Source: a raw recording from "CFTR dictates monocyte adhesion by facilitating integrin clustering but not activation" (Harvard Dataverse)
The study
The authors ask how the cystic fibrosis channel CFTR affects monocyte adhesion and integrins. In this assay, monocytes are filmed in a flow chamber with or without the chemokine CCL2 and with 0, 10 or 50 µM CFTR inhibitor, on three experiment days.

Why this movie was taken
It is one of many fields recorded to compare these conditions. This one has CCL2 and 50 µM inhibitor (compound and timing not recorded), 14 September 2022. "Adherence" is the assay name, not a description of each cell. The paper describes a P-selectin and ICAM-1 coating. Cell source, shear stress and time since perfusion began are not recorded; no addition during the movie is recorded. Single-panel greyscale transmitted light with DIC-like relief; nothing is fluorescent, so integrins cannot be seen. A dark band at the top or bottom appears to be the channel wall. Flow is right to left (inferred from motion). 30 raw frames, 0.1 s apart, 0 to 2.9 s (rate inferred); about 0.97 µm per pixel (inferred). Fixed contrast, no registration or shading correction. Cell density differs between fields.

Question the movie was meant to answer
Under flow with CCL2 and inhibitor, which monocytes stay in place, which move, and how fast?

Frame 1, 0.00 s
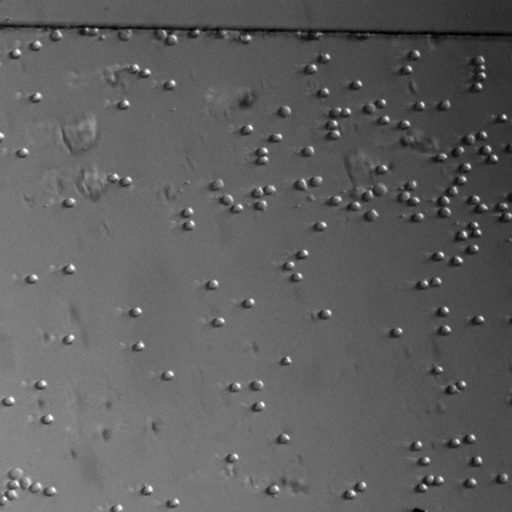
Monocytes are being carried through a flow chamber whose floor, according to the paper, bears P-selectin and ICAM-1, which stand in for inflamed endothelium. In such systems, monocyte PSGL-1 forms brief bonds with P-selectin that slow cells into rolling. CCL2, acting through CCR2, can then drive inside-out activation of β2 integrins such as LFA-1, whose bonds to ICAM-1 resist drag and bring cells to arrest. The experiment asks whether CFTR, an anion channel, affects this step. Other work reports that CFTR-deficient monocytes activate β2 integrins normally but fail to cluster them, and so adhere poorly (PMC13685610). With CCL2 and 50 µM inhibitor present, clustering rather than activation may therefore be the step at risk, but this field alone has no control to show it.

Over a hundred monocytes already lie near the focal plane, so delivery to the surface has happened before filming. Nearly all are compact and round, without clear spreading or a polarised front, which fits rolling, recent arrest or loose settling equally well. They are denser on part of the upstream side, often in pairs and short chains, and some line the channel wall. Cell-to-cell capture could build such groups, as could uneven delivery or slow flow near the wall. A few broader, paler cells may be flatter or slightly out of focus. One frame cannot separate adherent from moving cells; displacement over the next three seconds will.

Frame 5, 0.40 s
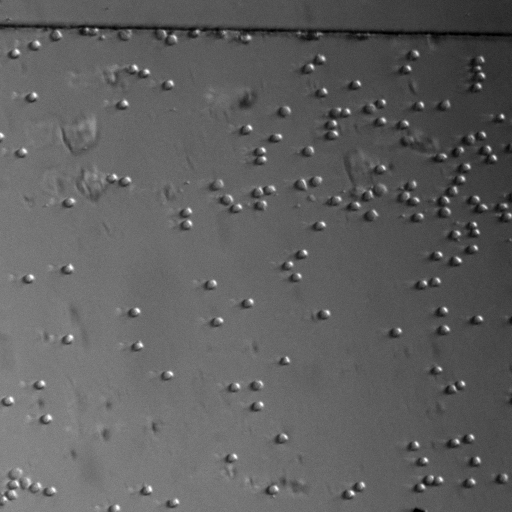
The monocytes separate into held and slowly moving groups. Most of the moving cells, small and round, creep downstream by only about 0.5–2 µm in 0.4 s, roughly 1–5 µm/s, while the channel wall and fixed surface features stay put, so this is not stage drift. Such slow, widely shared movement fits rolling, in which P-selectin bonds probably form at the leading edge and break at the rear. Weakly bound cells pushed by gentle flow could look similar, since shear is unknown.

A few move faster, about 9–16 µm/s. One beside a pair in the upstream group starts slowly, then slips about 3 µm in the last 0.1 s, as if its restraining bonds were failing.

Most of the broader, paler cells, much of the dense upstream group and many wall-lining cells show no measurable displacement. Integrin–ICAM-1 bonds may hold them, though neighbours or slower flow near the wall could contribute, and 0.4 s is too short to call this firm arrest. CCL2 plus inhibitor therefore coexists with both behaviours here.

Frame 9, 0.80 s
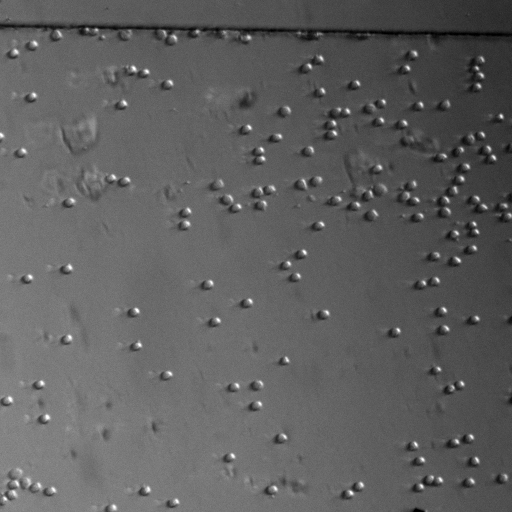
The same held and rolling populations persist, and differences between neighbours now point to each cell's own attachment. Most of the moving monocytes creep another 0.5–2 µm downstream, while the quickest few cover about 3–3.6 µm (roughly 8–9 µm/s). In one side-by-side pair in the sparser downstream area, one cell advances about 2.3 µm and its partner only about 0.7 µm. Adjacent cells meet nearly the same drag, so they probably differ in bond number, bond strength or contact area.

Movement also differs in rhythm. One lone cell glides fairly steadily at about 8 µm/s, whereas a cell beside a scuffed patch in the dense upstream group barely moves until about 0.5 s, then slips 1.5 µm in 0.1 s and keeps going. A pause and slip fits a few load-bearing bonds giving way; rolling neutrophils make similar microjumps when a tether breaks (PMC4928115), although surface roughness could also snag a cell.

The broader, paler cells, the wall-lining cells and the downstream cluster remain in place over 0.8 s. That makes stable attachment more likely but cannot identify integrin bonds or an inhibitor effect.

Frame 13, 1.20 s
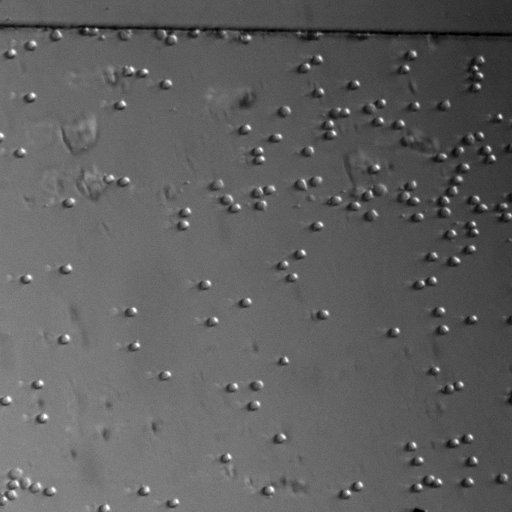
A fast, smeared object, probably a free monocyte, sweeps the length of the field between 1.0 and 1.2 s without being caught, at roughly 3 mm/s, and this shows what flow does to an unbound cell. The creeping monocytes cover only about 0.5–2.5 µm in 0.4 s, around a thousand times slower, so they cannot be loose cells nudged by gentle flow; bonds to the surface must be holding them back, as in selectin rolling.

Unequal speeds also change the spacing between neighbours. In one upstream pair, the trailing cell advances about 2.7 µm while the leader moves about 0.7 µm, so the gap narrows by 2 µm. Such catching up could help build pairs and chains without requiring the cells to bind each other. Nearby, a cell moves about 2.4 µm while its neighbour shifts 0.5 µm, again pointing to local attachment rather than flow alone.

The fastest roller, in the sparse area far from the visible wall, runs at about 20 µm/s for 0.3 s and then slows, suggesting few bonds. A cell in the dense group pauses, then slips about 3 µm by 1.0 s.

The broader, paler cells, most wall-lining cells and the downstream cluster have not measurably moved for 1.2 s. This strengthens the case for stable holding, but not for β2 integrin as its cause.

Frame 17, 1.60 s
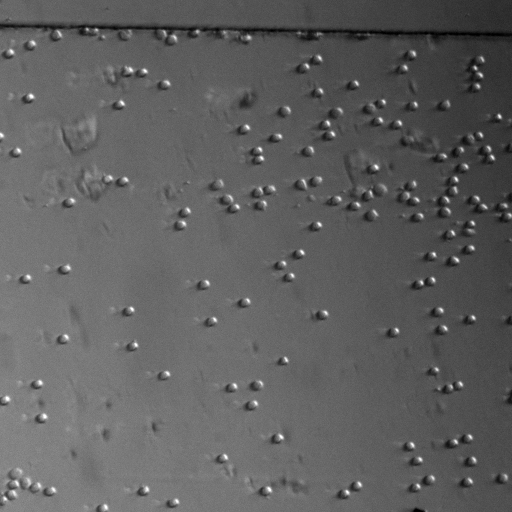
Two monocytes now let go of the surface and are swept away, so attachment is being lost as well as slowed. In the dense upstream group, a small cell touching the upstream side of a broader, stationary one fades at 1.4 s as a streak appears downstream of it, and the streak runs out of the field at 1.5 s, at 2 mm/s or more. The upstream member of a pair far from the visible wall follows at 1.5 s and has crossed most of the field by 1.6 s, at nearly 3 mm/s. Free-stream speed within 0.1 s means that no bonds were left to restrain them. Both partners stay put.

Neither detachment needed a collision, since both cells had been against their neighbours from the start. The second had crept nearly 3 µm, speeding up over its last 0.5 s as if its bonds were thinning out; the first had shifted less than 1 µm. Contact with the neighbour may have limited how much of each cell could bond to the floor, although chance bond failure is also possible.

A third cell, beside a neighbour in the dense group, slips about 3 µm in the last 0.1 s and smears, far slower than a free cell.

Most other rollers keep creeping 0.5–2 µm, a few cover 3.5–4.3 µm, and the broad and wall-lining cells hold. Without a control, none of this can be assigned to CFTR inhibition.

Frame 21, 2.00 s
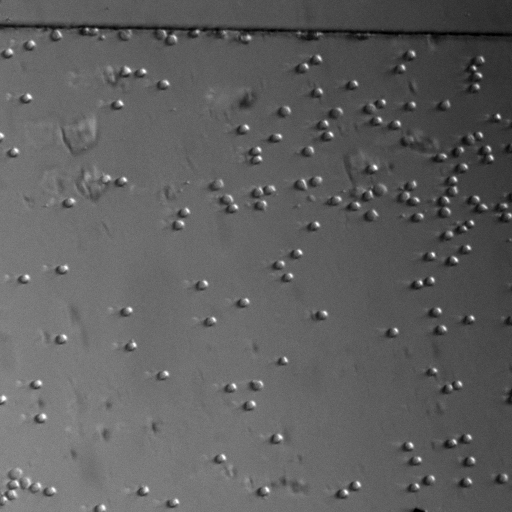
A slipping monocyte is braked before it can leave the surface. The small cell in the dense upstream group, smeared beside its neighbour at 1.6 s, moves about another 5 µm by 1.7 s (roughly 50 µm/s), then is sharp again and creeps only about 1 µm in the next 0.3 s. At that speed it ran some fifty times slower than the freely swept cells, so it probably never came loose. More likely some load-bearing bonds failed while other bonds or a stretched membrane tether held, and new P-selectin contacts then slowed it. It stops just downstream of its neighbour, so cell contact could also have helped. Braking within about 0.1 s does not require new CCL2-driven integrin activation.

The second detached cell is carried out of the field by 1.7 s without being recaptured, which shows how little chance a fully freed cell has to rebind here.

Elsewhere no further loss is clear. Most rollers creep 0.5–2 µm and the quicker ones cover about 2–3.5 µm, while the broader cells, most wall-lining cells and the downstream cluster remain held at 2 s. Bond breakage and re-formation thus coexist with stable holding.

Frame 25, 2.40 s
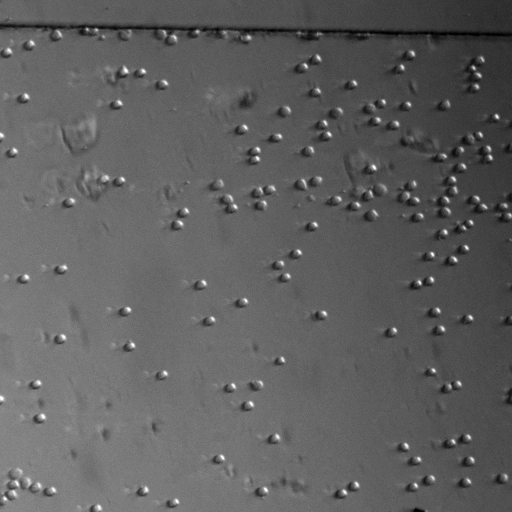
Another monocyte slips and is held, so bonds in this layer keep failing and re-forming. At the edge of the dense upstream group, a cell moves about 4 µm within 0.1 s (roughly 40 µm/s) by 2.1 s, then only about 1 µm through 2.4 s. It stops with no cell touching its downstream side, so surface bonds alone, remaining or new P-selectin contacts, could brake it. This weakens neighbour braking as a requirement, although surface roughness or an unseen membrane tether could also stop it.

Two faint, fast objects, probably free monocytes, streak through at 2.1–2.2 s and 2.3–2.4 s, each at 3 mm/s or more, and neither is caught. Fresh cells are thus still being delivered, but first capture is rare on this time scale, probably because a cell moving so fast, or too far above the floor, has little time to form a bond.

A small isolated cell pauses until 2.2 s and then slips about 2 µm by 2.3 s, whereas another in the dense group glides about 4.4 µm (11 µm/s) without a clear pause, suggesting steadier bond turnover.

Most rollers still creep 0.5–2 µm. No cell detaches, and the broader cells, most wall-lining cells and the downstream cluster remain held at 2.4 s. Whether inhibition alters this balance requires the control fields.

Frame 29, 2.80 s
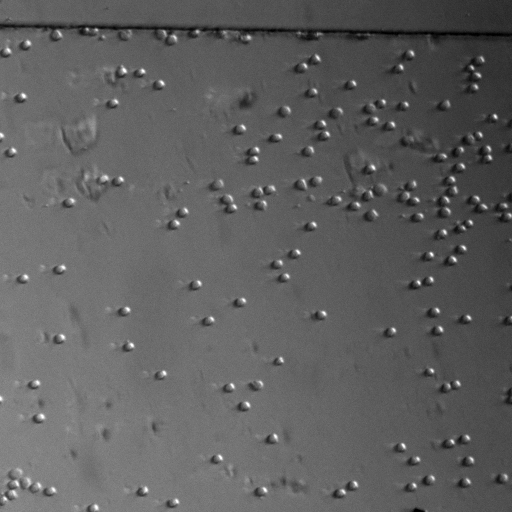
The monocyte layer stays in the same mixed state to nearly the end of the movie, with no detachment and no slip as large as the two earlier ones. Most rollers creep 0.5–2 µm, while a minority cover 3–4.6 µm. One lone cell slips about 2.4 µm by 2.5 s and then slows over the next 0.3 s, 4.6 µm in all. In a sparse pair, one cell creeps until 2.5 s, slips about 1.7 µm by 2.6 s, then moves on while its partner advances only 0.6 µm, again fitting a few load-bearing bonds failing locally.

A few monocytes far from the visible wall, including isolated small ones, show no movement, and a cell close to the wall moves about 3.4 µm. Neighbours, wall shelter and a broad shape are therefore not required for holding; each cell's own bonds probably matter more. The broad cells, most wall-lining cells and the downstream cluster remain held for 2.8 s. Held and rolling cells have not exchanged places: no roller has come to a lasting stop and no held cell has begun to roll. Two discrete states fit integrin-mediated arrest beside selectin rolling, but do not prove it.

Under CCL2 plus inhibitor, monocytes can thus be held, roll and slip without being lost; whether the proportions have changed needs the control fields.

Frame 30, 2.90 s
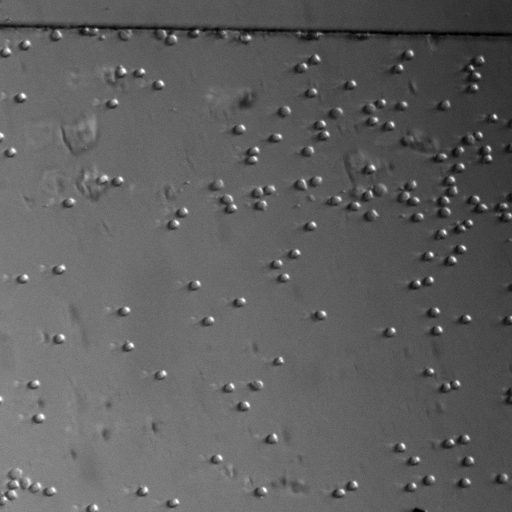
The monocyte layer shows no new behaviour in this last 0.1 s: no cell detaches or makes a large slip. The moving cells typically shift by less than about 0.5 µm. A few of the quicker rollers advance about 1–1.7 µm, including the lone cell in the sparse area, in line with their earlier 10 µm/s or so and with bonds still turning over beneath them. The broad cells, most wall-lining cells and the downstream cluster stay put.

Over 2.9 s, then, two distinct states coexist: held cells, which have moved less than 1 µm in all, and creepers averaging about 2–5 µm/s, with a faster minority and rare slips of 40–50 µm/s that end in renewed creeping. Two monocytes lost all restraint and left at free-stream speed, and none of the free cells passing at about 3 mm/s was caught. The spread among creepers probably reflects differences in each cell's load-bearing bonds. Holding for under 3 s is too brief to establish firm integrin-mediated arrest, and any effect of CFTR inhibition can be judged only against the control fields.

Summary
In such systems, P-selectin bonds slow monocytes into rolling, and CCL2 can activate integrins that hold them on ICAM-1. Cells were already at the surface at 0 s. By 0.4 s they had separated into held cells and downstream creepers. Free cells crossed the field at about 3 mm/s, a thousand times faster, so the creepers were restrained by bonds, which fits rolling although rotation was not resolved.

Most moving cells averaged about 2–5 µm/s, with a faster minority at 8–20 µm/s over short intervals, and neighbours often differed, which suggests differences in each cell's own bonds.

Two cells detached at 1.4–1.6 s and left at 2–3 mm/s. Both had rested against held neighbours from the start. Two others slipped 4–8 µm at about 40–50 µm/s around 1.5–1.7 and 2.0–2.1 s, far too slowly to have been free, and then crept again. No creeper came to a lasting stop and no held cell began to roll.

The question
Mostly answered. Comparing 0.00 with 2.90 s shows which cells stay: nearly all tracked wall-lining cells, the downstream cluster, the broader cells and much of the dense group, 56 of 140 tracked cells (40%), each moving under about 1 µm. The others moved about 4–24 µm in all. The 1.30–1.70 s frames show the losses.

Speeds depend on an inferred frame rate and scale. Three seconds cannot establish firm arrest, and integrins are unseen. In other fields from the same day, about 1–2% of cells stayed in place with neither CCL2 nor inhibitor (two fields), 13–19% with inhibitor alone (one field), and 85% in a second field like this one. That fits a role for CCL2 in holding, but the two treated fields differ twofold and density varies, so this is only suggestive. Without a field with CCL2 and no inhibitor, nothing can be said about CFTR.

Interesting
1. Held monocytes concentrate in a strip running along the flow: about 30 of 43 tracked cells in it stay, against 4 of 54 farther from the visible wall (downstream cluster excluded). The second treated field shows similar strips. Uneven ligand or chemokine coating, or local flow, could cause this. I am confident of the pattern but not of the cause. Labelling P-selectin, ICAM-1 and CCL2 and tracking flow beads would test it.

2. Both lost cells touched the upstream side of a held neighbour. Contact might limit surface bonding or alter drag. Confidence in the detachments is high, but low in the link to contact with two events. Longer movies could compare loss rates for paired and single cells.

3. Two fast slips ended in renewed slow motion within about 0.1–0.2 s, without the cells reaching free-stream speed. Rolling neutrophils make such microjumps when a load-bearing tether breaks (PMC4928115), so remaining bonds or tethers may have braked them. I am confident of the slips, less so of the mechanism. Faster imaging with membrane dye and P-selectin or integrin blockade would separate these explanations.

